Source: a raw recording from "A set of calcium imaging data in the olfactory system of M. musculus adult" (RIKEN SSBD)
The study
In vivo two-photon GCaMP imaging of the adult mouse olfactory system (sensory neuron cell bodies, their axon terminals in glomeruli, and mitral/tufted cell dendrites and cell bodies), comparing activity during nasal airflow and during odors at several dilutions.

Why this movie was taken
It is one recording of that collection, not chosen for what it shows. A living, tracheotomized mouse expresses GCaMP3 in mitral/tufted cells (dendrites in glomeruli, inferred). Odor: cineol 1:100 (dilution inferred from the file name), with artificial sniffing, one cycle per 0.6 s (inferred). Odor onset, about 55 s, is inferred from other trials; offset is not given. Both panels show the same 509 x 509 µm field (1.99 µm per pixel). Left: fluorescence, fixed contrast, lightly smoothed. Right: dF/F against the mean of 48-53 s, 4 µm blur: black no change, red +30%, yellow +80%, white +150% or more, blue -25%, cyan -50%. 88 frames, 0.429 s apart, 3-frame running mean, cover 39.9-77.3 s of an 81 s recording. There is no motion or bleaching correction, and detector offset is not subtracted. Single sniffs cannot be resolved; fast flicker or banding may be aliasing.

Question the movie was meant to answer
Does fluorescence in this field change around the inferred odor time, and if so where, when and in which direction?

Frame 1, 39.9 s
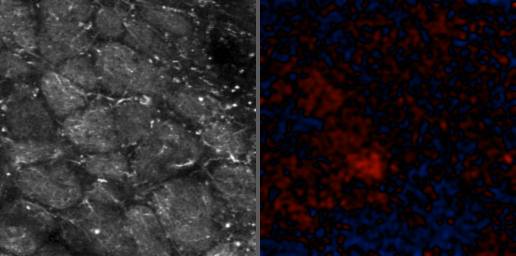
The mitral and tufted cells, the output neurons of the mouse olfactory bulb, are in their pre-odor state here, about 15 s before the inferred odor onset. Their GCaMP3-filled dendritic tufts pack into rounded glomeruli, mostly 60-120 µm across. The dark seams between them probably hold unlabelled periglomerular cells, and the bright threads crossing the seams are probably dendrites.

From other work, each glomerulus collects axons from sensory neurons expressing one receptor type. Those axons release glutamate onto the tufts, while local interneurons inhibit both the axons and the tufts. Calcium entering the tufts raises GCaMP3 fluorescence, so the signal reports the output cells' excitation after this local processing. Airflow alone can drive some glomeruli, because sensory neurons also respond to mechanical stimulation; a recent paper, reviewing earlier imaging, puts airflow responses in sensory axons at about half of glomeruli (PMC13116878). Cineol, carried on the same artificial sniffs, will test which glomeruli it excites, suppresses or leaves alone.

Activity is already uneven. One small central glomerulus sits about 14% above its 48-53 s reference on average, with only about 5% in the rounded glomerulus above it and the oval one above that, while the large glomerulus toward the lower right is about 3% lower. These patches follow glomerular outlines, so they probably reflect ongoing airflow-driven or spontaneous activity, though slow drift or bleaching could add to the smaller ones.

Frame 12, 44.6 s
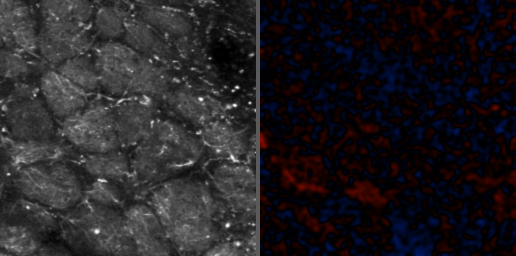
The mitral and tufted tufts are fluctuating glomerulus by glomerulus well before cineol is due, with no sustained change across the field. The small central glomerulus falls from about 14% above its reference to near reference within a second. That is too fast for bleaching, so the earlier elevation was probably a brief calcium transient; the tissue barely moves, so displacement is a weak alternative.

The narrow glomerulus beside the large lower one dips to about 8% below reference at 41.2 s and stays mildly low in most frames, while the large one goes from about 3% below to slightly above by 42-43 s. Their separation suggests that each tuft group follows its own balance of sensory input and local inhibition.

The small wedge-shaped glomerulus below the central one rises to about 7% at 42.5 s, drops back, and is weakly up again by 44.6 s, as is a thin dendrite-like line in the large rounded glomerulus to its left. The line is probably a dendritic calcium rise. An odor response will need to be larger or longer than these fluctuations, which may include aliased sniff-locked activity.

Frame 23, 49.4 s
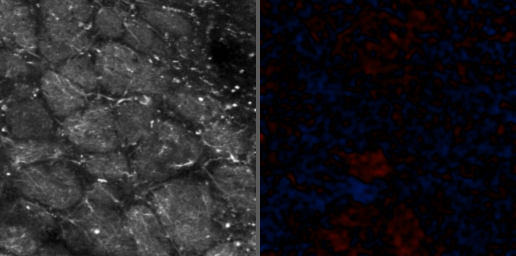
The output cells' tufts keep taking turns in brief, weak calcium rises, still before the inferred cineol onset. The large lower-left glomerulus, which showed the thin line earlier, falls to near reference by 45.5 s, rises patchily from 46.3 s, reaches only about 7% above reference across most of its tufts by 47.6 s, then is nearly back by 48.5 s. A rise confined to one glomerulus and spanning its neuropil argues for calcium entry across its shared tufts more than displacement.

Neighbours do not follow in step. The wedge-shaped glomerulus goes from about 8% above to 5-6% below reference, while by 49.4 s the small central glomerulus above it and the narrow lower one are raised by 3-4%. Each glomerulus probably receives its own airflow-driven or spontaneous input, with local interneurons helping to end each rise. The dips could reflect inhibition or simply less excitation, and aliased sniffing could contribute to the apparent alternation.

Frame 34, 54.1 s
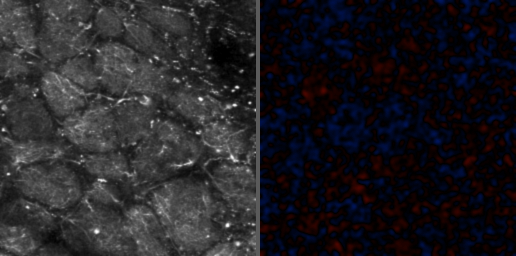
The tufts are still exchanging local calcium rises and falls, and no sustained odor-like response has appeared just before cineol is due. The small central glomerulus drops to near reference by 50.2 s and about 5% below it by 51.1 s. The narrow lower glomerulus stays 3-5% up through 51.1 s, then is 4-6% below reference from 51.9 to 53.2 s. Meanwhile the wedge-shaped glomerulus rises, peaking at about 17% at 52.8 s, the largest transient in this pre-odor period, and both are close to reference by 54.1 s.

The wedge's rise stays within its outline, so its tufts were probably excited together by airflow-driven or spontaneous input. The narrow glomerulus falling as the wedge rises could suggest lateral inhibition, but timing alone cannot show it. The reference itself includes the narrow glomerulus's raised phase, but that phase is too small to account for the whole dip. Aliased sniffing also remains possible.

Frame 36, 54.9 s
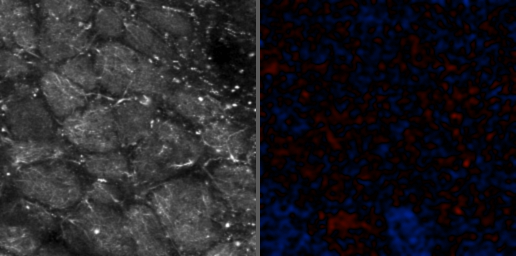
The tufts show only small divergences at the inferred cineol onset, no larger than those in clean air. Between 54.5 and 54.9 s, the glomerulus below the wedge-shaped one rises patchily by about 2%. The narrow glomerulus beside it drops to about 6% below reference and tissue in the lower-left corner to about 4% below. The narrow glomerulus shows the clearest dip, filling most of its outline.

This could be the first edge of an odor response: the three-frame mean lets fluorescence from about 55.3 s bleed into this frame. Cineol would then be exciting one tuft group while interneurons, recruited by that input or neighbouring ones, suppress others. More likely it is another turn of the ongoing fluctuations, since the narrow glomerulus dipped by as much or more twice before odor. Aliased sniffing could also contribute. Persistence over the next few sniffs would favour an odor response; the rest of the field shows no comparable change.

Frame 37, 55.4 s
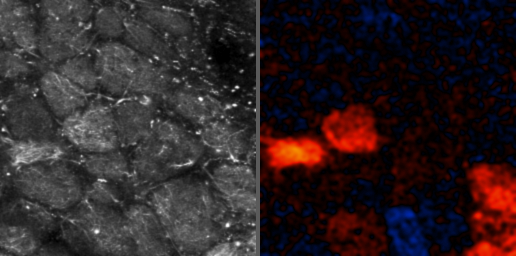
The output cells now give a clear, selective response at about the inferred cineol onset. In one frame interval, the tufts of four glomeruli rise together: the elongated one at the left edge averages about 45% above reference, while the rounded one beside it and two at the lower right edge reach about 20-27%. The glomerulus below the wedge joins weakly, at about 7%. Each rise fills its glomerulus and stops at its border, with raw fluorescence brightening too, so tissue movement is unlikely.

Scattered glomeruli rising together fits odor input: cineol probably binds receptors on several sensory-neuron types, whose axons release glutamate onto these tufts. If the three-frame mean is centred, most of the rise comes from about 55.8 s and is roughly three times larger than displayed. All the responders lie in the later-scanned half of the field, so odor drive arriving partway through a scan could favour them.

These glomeruli were near reference at 54.9 s, so the small changes I then called a possible first edge were probably ongoing fluctuation. The narrow glomerulus remains about 6% below reference; lateral inhibition could now contribute, but its dip began before this response.

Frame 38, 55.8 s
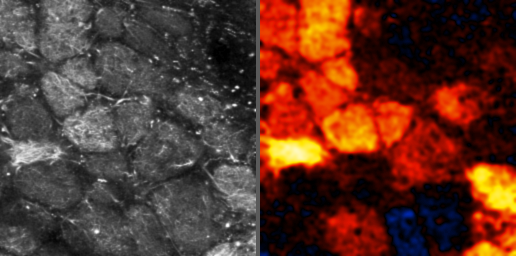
The cineol response spreads from a few output-cell groups to many within one frame interval. The tufts of the elongated glomerulus climb to about 110% above reference, the rounded one beside it to roughly 57%, and the upper one at the lower right edge to about 74%. Most upper-left glomeruli go from near reference to about 30-55%, while the dark seams between them persist, so each tuft group is probably driven by its own sensory axons.

The staggered start could reflect stronger drive reaching the first glomeruli sooner. Line-by-line scanning probably adds an apparent delay higher in the field, but the triangular glomerulus directly beside the rounded one also lagged at the same height, so part of the stagger is real.

The response remains selective: the large glomerulus right of the upper-left cluster rises only about 8%. The narrow lower one stays about 5% down and its large neighbour about 2% down. Both are within the pre-odor fluctuation, so nothing yet shows lateral inhibition.

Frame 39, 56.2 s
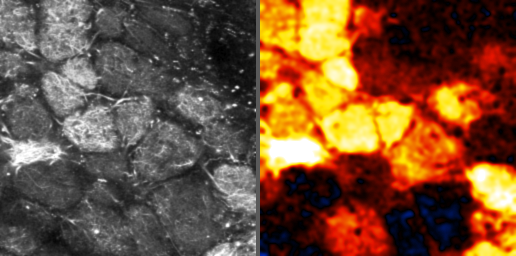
The cineol response deepens in tufts already recruited. The elongated glomerulus now reaches about 150% above reference, the display limit, the small one below the upper-left cluster about 130%, and most upper-left glomeruli and the rounded one beside it about 65-105%. Part of this climb is the three-frame mean catching up: allowing for it, many upper-left tufts were already near full amplitude in their first responding frame. The rounded glomerulus, the large one right of centre and the small one below the upper-left cluster do still build, probably as sensory glutamate release sums over successive sniffs and slow GCaMP3 follows.

The large glomerulus right of centre joins more weakly and unevenly, from roughly 20% to 50%. Its active patches may be differently driven tufts, and its dark spots unlabelled cell bodies. The large glomerulus beside the upper-left cluster stays only slightly raised, at about 17%, so adjacency to strongly active tufts is not enough to excite it.

The narrow lower glomerulus returns to about reference, and the large lower-left one stays there apart from faint patches. Neither shows inhibition while excitation is climbing fastest.

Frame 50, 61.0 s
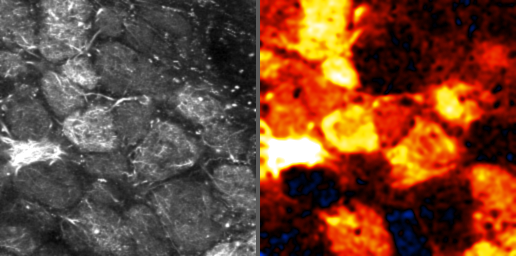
The cineol response peaks in most tuft groups at about 57 s, then separates into short-lived and sustained forms. The triangular glomerulus reaches about 150% above reference at 57.1 s but falls to about 30% by 61.0 s, while the rounded one sharing its border is still near 75% and the elongated one remains at the display limit. Such neighbours argue against bleaching or indicator kinetics alone. Receptor adaptation, presynaptic inhibition of sensory axons or local inhibition of the tufts could differ between glomeruli; falling odor concentration could also release low-affinity receptors first. Within the rounded glomerulus, the core fades faster than the left rim from about 58 s, opening a gap of about 20 points by 61.0 s.

Onset order does not predict persistence: the early upper glomerulus at the lower right edge falls from about 136% to 47%, whereas the weak, slower one below the wedge builds to about 45-50% and holds.

The wedge-shaped glomerulus rises late, to about 17% near 58-59 s, and is back near 5% by 61.0 s; this resembles its pre-odor transients. The narrow lower glomerulus dips to about 7% below reference at 58-59 s but eases to 3%, and the large lower-left one is only 1-3% low. Both are within pre-odor fluctuation, so suppression is not yet established.

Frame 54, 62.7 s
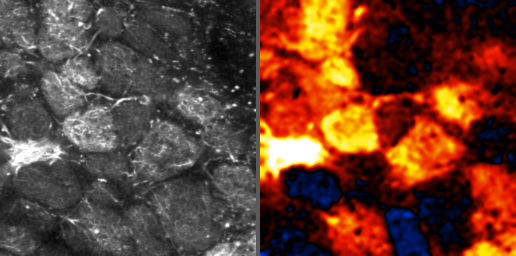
The output cells are losing excitation slowly and unequally, while two glomeruli slip as wholes slightly below reference. The triangular glomerulus falls steadily from about 30% to 14% above reference, and the small one below the upper-left cluster from roughly 120% to 95%. Its rounded neighbour barely changes and the elongated one stays at the display limit, so its own decline, if any, is hidden. This gradual course fits adapting sensory input or sustained local inhibition more than an abrupt end of odor, which would probably pull all of them down. In other GCaMP imaging of the bulb, weakening after prolonged odor was traced mainly to the sensory neurons themselves (PMC4585128).

The large lower-left glomerulus goes from near reference to about 4-5% below across most of its tufts by 61.8-62.7 s, and the narrow one from 3% to about 8% below. Both follow glomerular borders, which fits suppression through interneurons or reduced sensory release. However, the narrow one's large neighbour and unresponsive tissue at the right edge also slip by 3-4 points, so bleaching or a field-wide loss of background activity may explain part of it.

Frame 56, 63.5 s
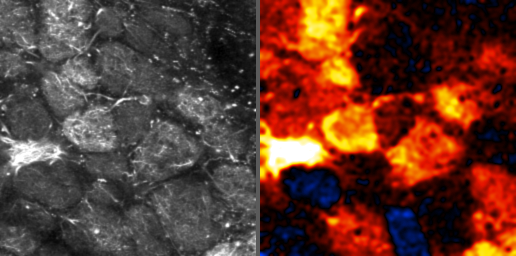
The excited output cells keep losing calcium gradually, while the suppressed tufts hold their low level. The large glomerulus right of centre falls from roughly 46% to 37% above reference, and most upper-left glomeruli slip, some by 10 points or more. The rounded one falls from about 72% to 57%, with rim and core losing similar amounts, so its brighter left rim, still about 20 points above the core, is kept rather than newly made. Tufts of different mitral or tufted cells, or zones with different sensory input, may hold different calcium levels within one glomerulus. The elongated glomerulus's display-limited area shrinks at its edges, a first hint that its excitation is weakening too. With no abrupt drop, this still fits adaptation or sustained inhibition, though slowly clearing odor is possible.

The large lower-left glomerulus stays about 6% down and the narrow one about 7% down. The narrow one's large neighbour returns to about reference, so uniform bleaching is a weaker explanation for the two persistent dips, and local suppression or loss of background drive a stronger one.

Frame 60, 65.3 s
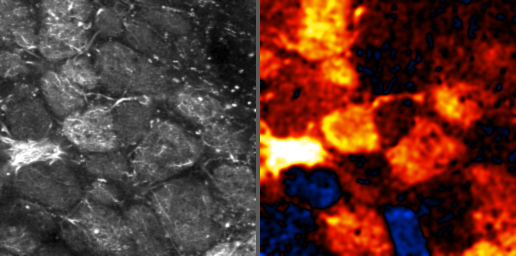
The cineol-driven output cells are still slowly losing calcium, with no abrupt drop that would mark odor offset. The large glomerulus right of centre slips by about 5 points, as do the weaker upper-left tufts and those at the lower right edge. The rounded glomerulus dims slightly but keeps its brighter rim, and the one just left of the narrow glomerulus rises again, from about 26% to 35%. The wedge-shaped glomerulus also climbs, from near reference to about 17%, so two neighbours gain excitation while the rest lose it. Such reversals are unlikely to come from receptor adaptation alone; shifting local inhibition or renewed background drive could add to it.

A thread along the upper border of the triangular glomerulus stays about 30% up, although that glomerulus is now only about 10% above reference. The thread reaches the rounded glomerulus and runs to a bright, round body, so it is probably a tufted cell's dendrite carrying the rounded glomerulus's sustained excitation; the body itself changes much less.

The narrow glomerulus deepens to about 10% down. The large lower-left one turns patchy at 64.0-64.4 s, at about 3-4% down, then returns to about 6%, so the dip fluctuates. The lower-left corner is about 4% down.

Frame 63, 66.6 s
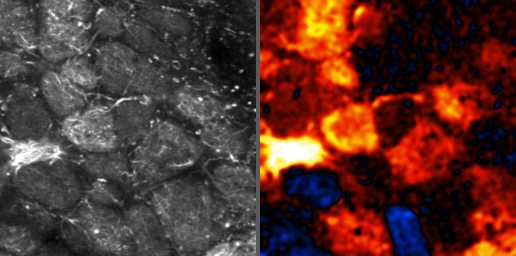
The excited output cells keep losing calcium at different rates, still without the abrupt drop expected if odor ended sharply. The large glomerulus right of centre changes most, easing steadily from about 32% to 22% above reference. Its stronger lower-left patch fades most, so its tufts become more alike, probably because the most strongly driven ones adapt or are inhibited further. The glomerulus above it to the right also dims, from about 52% to 44%, while the rounded one declines by about 7 points and the elongated one stays at the display limit. The wedge-shaped glomerulus peaks again at about 18% at 66.1 s and has halved by 66.6 s, like its earlier transients.

The dendrite-like thread above the triangular glomerulus weakens a little but remains well above that glomerulus, still in keeping with the rounded glomerulus's sustained drive.

The narrow glomerulus stays 9-11% down and the large lower-left one about 5-6% down. Suppression therefore does not shrink as excitation wanes, which argues weakly against cineol clearing, though inhibition could outlast it. The lower-left corner drifts to about 6% down.

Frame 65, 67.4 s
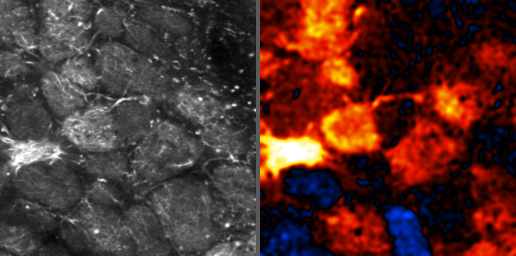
The output cells keep losing cineol-evoked calcium, mostly in small steps, but one tuft group now drops sharply. The bottom glomerulus at the lower right edge, among the first to respond, halves from about 54% to 27% above reference, nearly all of it in the last frame. The two above it and the one left of the narrow glomerulus slip by about 5 points, while the large glomerulus right of centre and the rounded one hardly change. The glomerulus above it to the right keeps its bright core, so the dimming I noted there has not continued. So fast a loss does not look like adaptation: sensory drive to this glomerulus has probably fallen. Because the bottom lines are scanned last in each frame, it could also be the first to register a drop shared by the field; the next frames must decide.

The narrow glomerulus deepens to about 14% down, and the lower-left corner to about 7%, while the narrow one's large neighbour and the small central glomerulus below the rounded one stay at reference. Spreading inhibition or waning background drive could explain these local dips. There is no abrupt fall across the field yet.

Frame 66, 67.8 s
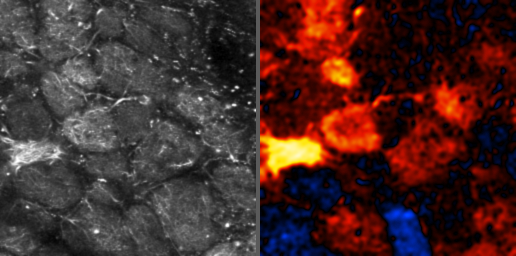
The excited output cells now lose calcium together, and faster than during the slow decline. In one frame interval the elongated glomerulus drops off the display limit to about 110% above reference, the rounded one falls from roughly 45% to 29%, and the large one right of centre from about 22% to 15%. The upper-left tufts, the glomerulus above and right of centre and those at the lower right also dim. A simultaneous fall in tufts that had been decaying at different rates points to a shared cause, most likely cineol leaving the airflow and sensory axons releasing less glutamate. The bottom glomerulus's drop one frame earlier fits this, since its lines are scanned last. The running mean softens the step, and aliased sniffing could mimic it, so the next frames must confirm it.

The small glomerulus below the upper-left cluster barely falls, perhaps because its receptors respond to lower residual odor. The rounded glomerulus's dendrite-like thread dims with it, supporting their link. The narrow glomerulus stays about 14% down and the large lower-left one about 4%, so inhibition has not clearly lifted with the excitation.

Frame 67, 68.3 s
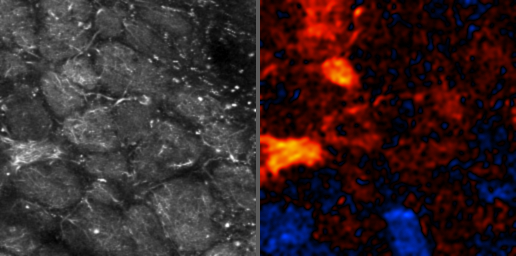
The output cells' shared loss of calcium continues, so I now read 67.8 s as the start of odor offset rather than aliased sniffing. The rounded glomerulus drops from about 29% to 8% above reference, keeping only patches of its rim, and the elongated one from about 110% to 55%. The large glomerulus right of centre and the one above it fall to about 8-13%, and those at the lower right to near or below reference. Successive steps of about 16 and 21 points in the rounded glomerulus suit a three-frame mean passing over a much quicker fall, so sensory axons probably release far less glutamate within about a sniff or two; GCaMP3's slow decay would stretch the rest.

The small glomerulus below the upper-left cluster declines far less, to about 50%, perhaps through higher receptor sensitivity to residual cineol or slower calcium clearance. The dendrite-like thread is nearly back to reference with the rounded glomerulus, although a short streak along that glomerulus's upper border stays about 26% up.

Suppression separates too: the large lower-left glomerulus returns to about reference as excitation ends, which fits odor-driven inhibition lifting there, while the narrow one stays about 13% down and the lower-left corner deepens to 11%.

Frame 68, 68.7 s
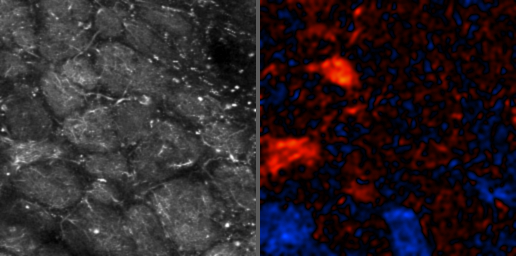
The output cells are nearly back to baseline two frames after the apparent odor offset, with only two tuft groups strongly active. The elongated glomerulus more than halves, from about 55% to 23% above reference. The small one below the upper-left cluster, which had seemed to resist, falls from about 50% to 36%; its loss was delayed and remains proportionally smaller. Residual cineol at sensitive receptors or slower calcium clearance could explain that lag. The rounded glomerulus and the dendrite-like thread beside it are both at reference, consistent with a shared drive, and the upper-left tufts retain only patches. A short streak along the rounded glomerulus's upper border, separate from the thread, stays about 22% up, so its calcium probably clears more slowly or it belongs to another cell.

The upper glomerulus at the lower right edge, strongly excited by cineol, is now about 7% below reference, perhaps from lingering inhibition. The lower-left corner deepens to about 14% below and the narrow glomerulus stays about 11% down, whereas the large lower-left one is at reference: only some of the low signal ends with the excitation. The wedge-shaped glomerulus rises to about 11%, possibly resuming its pre-odor fluctuations.

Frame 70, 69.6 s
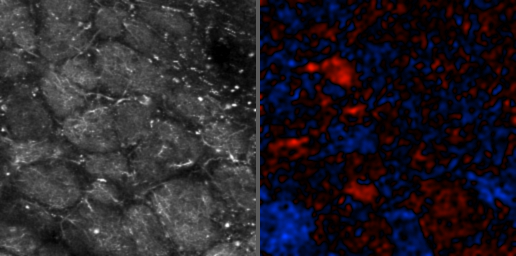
Some output cells are settling past baseline rather than simply returning to it, as the last excited tufts lose calcium. The upper glomerulus at the lower right edge deepens to about 9% below reference, and the rounded one, also strongly driven by cineol, slips to about 7% below across its lower part. This undershoot could reflect lingering interneuron inhibition, depressed sensory release or a calcium-activated afterhyperpolarization; in the lower right glomerulus it exceeds that glomerulus's own pre-odor fluctuation.

The elongated glomerulus is down to a band along its upper edge at about 16% above reference, while the small one below the upper-left cluster falls to about 18%. The short streak along the rounded glomerulus's upper border barely fades even as the glomerulus dips, which strengthens the case for slower local calcium clearance or an independent source.

The narrow glomerulus rises from about 11% to 4% below reference and its large neighbour to about 5% above, while the wedge-shaped one holds about 12%. Suppression may be lifting there as background input resumes. The lower-left corner remains about 12% down.

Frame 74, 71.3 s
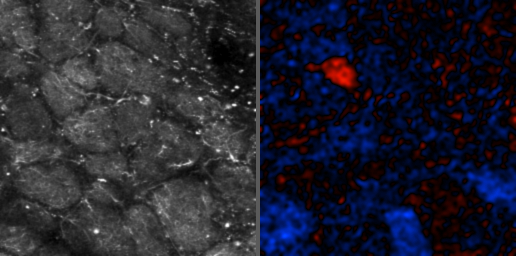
The output cells are mostly settling at or slightly below reference, but one tuft group has stopped declining. The small glomerulus below the upper-left cluster bottoms at about 16% above reference at 70.0 s, then rises to about 20% at 70.4 s and 23% by 71.3 s. Slow calcium clearance alone cannot produce a rise, so these cells are probably re-excited, by residual cineol, airflow or recurrent excitation among their dendrites.

The elongated glomerulus loses nearly all its remaining signal. The short streak along the rounded glomerulus's upper border finally fades too, which fits slow local calcium clearance. The upper glomerulus at the lower right edge sinks to about 14% below reference, the clearest undershoot in a cineol-excited glomerulus, while the rounded glomerulus and parts of the upper-left cluster are only about 5% down, where slow drift or bleaching could contribute.

The narrow glomerulus sinks back to 8% below by 70.4 s and 13% by 71.3 s, so its rise at 69.6 s was a fluctuation rather than suppression lifting. The wedge-shaped glomerulus stays about 10% up until 70.4 s, then drops to about 6% below reference within two frames, like its brief pre-odor transients. The narrow one does not rebound as the wedge falls, which weakens a simple inhibitory link between them.

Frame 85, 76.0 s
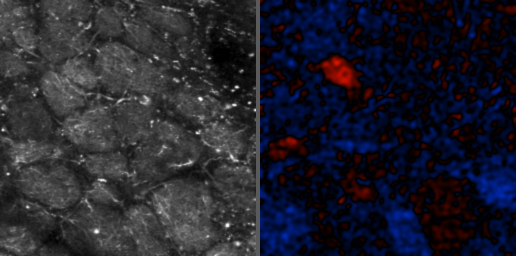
Most output cells have left the odor response, and background activity is moving between glomeruli again as it did before cineol. The large lower-left glomerulus left of the wedge-shaped one, slightly low during odor, rises weakly at 72.1 s, fades, then reaches about 4-6% above reference across its tufts at 74.7-75.2 s. By 76.0 s it is near reference and the wedge is up by about 5% instead. The small central one is about 3-4% up from 73.9 to 74.7 s, overlapping the large lower-left one, so these groups sometimes share drive, probably airflow or spontaneous input, though aliasing could contribute.

The small glomerulus below the upper-left cluster stays about 17-26% up, peaking at 72.1 s, some 8 s after apparent offset. Passive calcium decay should have continued, so ongoing excitation is likelier. The elongated glomerulus is not finished either, as I had implied: a band along its upper edge returns to about 13%, dims at 75.2 s, then recovers to about 10%.

The narrow glomerulus and lower-left corner stay 9-15% down through 74.3 s, then ease to about 6-9%. Earlier reversals in the narrow one make recovery tentative. The upper glomerulus at the lower right edge stays 11-14% down throughout.

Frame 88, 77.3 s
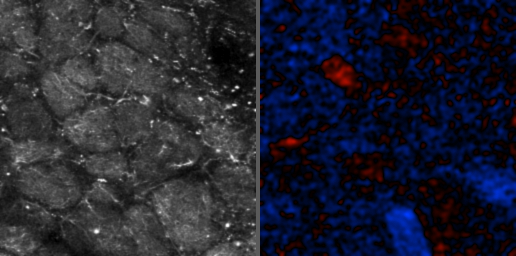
The output cells end the sequence with background activity moving between glomeruli and a few after-effects of cineol still present. The wedge-shaped glomerulus, about 7% up at 76.4 s, is joined by the small central one above it. The central tufts reach only about 5% above reference at 76.9 s while the wedge fades, then both ease by 77.3 s. This brief overlap and turnover resembles the pre-odor transients, so airflow-driven or spontaneous input probably drives it, though aliased sniffing remains possible.

The narrow glomerulus deepens to about 14% below reference, so the easing I noted was another fluctuation, and its low signal is not tied to the presence of odor. The lower-left corner does move closer to reference, at 2-4% down, while the upper glomerulus at the lower right edge, excited by cineol, stays about 14% down, perhaps from lingering inhibition or depressed sensory release. Other tissue, excited or not, is 3-6% down, so part of each dip could be slow drift or bleaching.

The small glomerulus below the upper-left cluster remains about 14% up, weaker than before, and the elongated one keeps only its upper band at about 10%. Residual excitation therefore outlasts apparent offset by over 9 s in selected tufts.

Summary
Mitral and tufted cells receive glutamate from sensory axons in glomeruli, while local interneurons inhibit both partners; GCaMP3 reports the resulting calcium in the tufts. From 39.9 to 54.9 s, single glomeruli rose and fell briefly, by 17% or less on average, probably through airflow-driven or spontaneous input. At 55.4 s four glomeruli brightened together, and by 55.8 s many had joined. Most peaked near 57 s, the strongest at or above 150%. The triangular glomerulus then fell to about 30% by 61.0 s, while its rounded neighbour was still near 75%, so adaptation or inhibition probably differs between glomeruli. The large lower-left and narrow glomeruli slipped below reference only late in the response. A shared fall from 67.8 s, near complete by 68.7 s, probably marks odor leaving the airflow. One strongly excited glomerulus at the lower right edge then undershot to 14% below, background fluctuations resumed, and the small glomerulus below the upper-left cluster was still about 14% up at 77.3 s.

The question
Yes: fluorescence changes at the inferred odor time, and the movie answers clearly for increases. They start at 55.4 s, spread by 55.8-56.2 s, last about 12 s and fall from 67.8 s. They fill selected glomeruli at the left, upper left, right of centre and lower right, while the glomerulus beside the upper-left cluster responds only weakly and briefly. Two further cineol trials of the same field show the same pattern within about a frame. For decreases the answer is partial. The large lower-left glomerulus is only about 5% down at 61-67 s, but it recovers at offset and dips during odor in all three trials. The narrow one reaches 14% down, but it dipped before odor and stays low after it. Onset and offset are inferred, and without a blank the trials cannot prove cineol specificity.

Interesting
1. Touching glomeruli kept different response durations (triangular versus rounded), and did so in all three trials. This could reflect receptor adaptation, presynaptic inhibition or tuft inhibition. The difference is clear, its cause unknown. Imaging sensory terminals and tufts together, with GABA-B receptors blocked, would separate these.

2. The small glomerulus below the upper-left cluster fell late, then rose from 16% at 70.0 s to 26% at 72.1 s and stayed up over 9 s after apparent offset. Sensitive receptors holding residual cineol, or recurrent excitation, could sustain it. The persistence is clear here, but in the other two trials it fell below 5% by about 73 s, so it is not a fixed response. More trials with measured odor concentration, and blanks, would test it.

3. Calcium was uneven within glomeruli: the rounded one kept a brighter rim from about 58-61 s, and the elongated one ended as an upper band. Different cells' tufts, or input zones, may decay separately. Both patterns recur in the other two trials, so a chance focus shift is unlikely, though an odor-linked one is not excluded. Sparse labelling and volumetric imaging would test it.

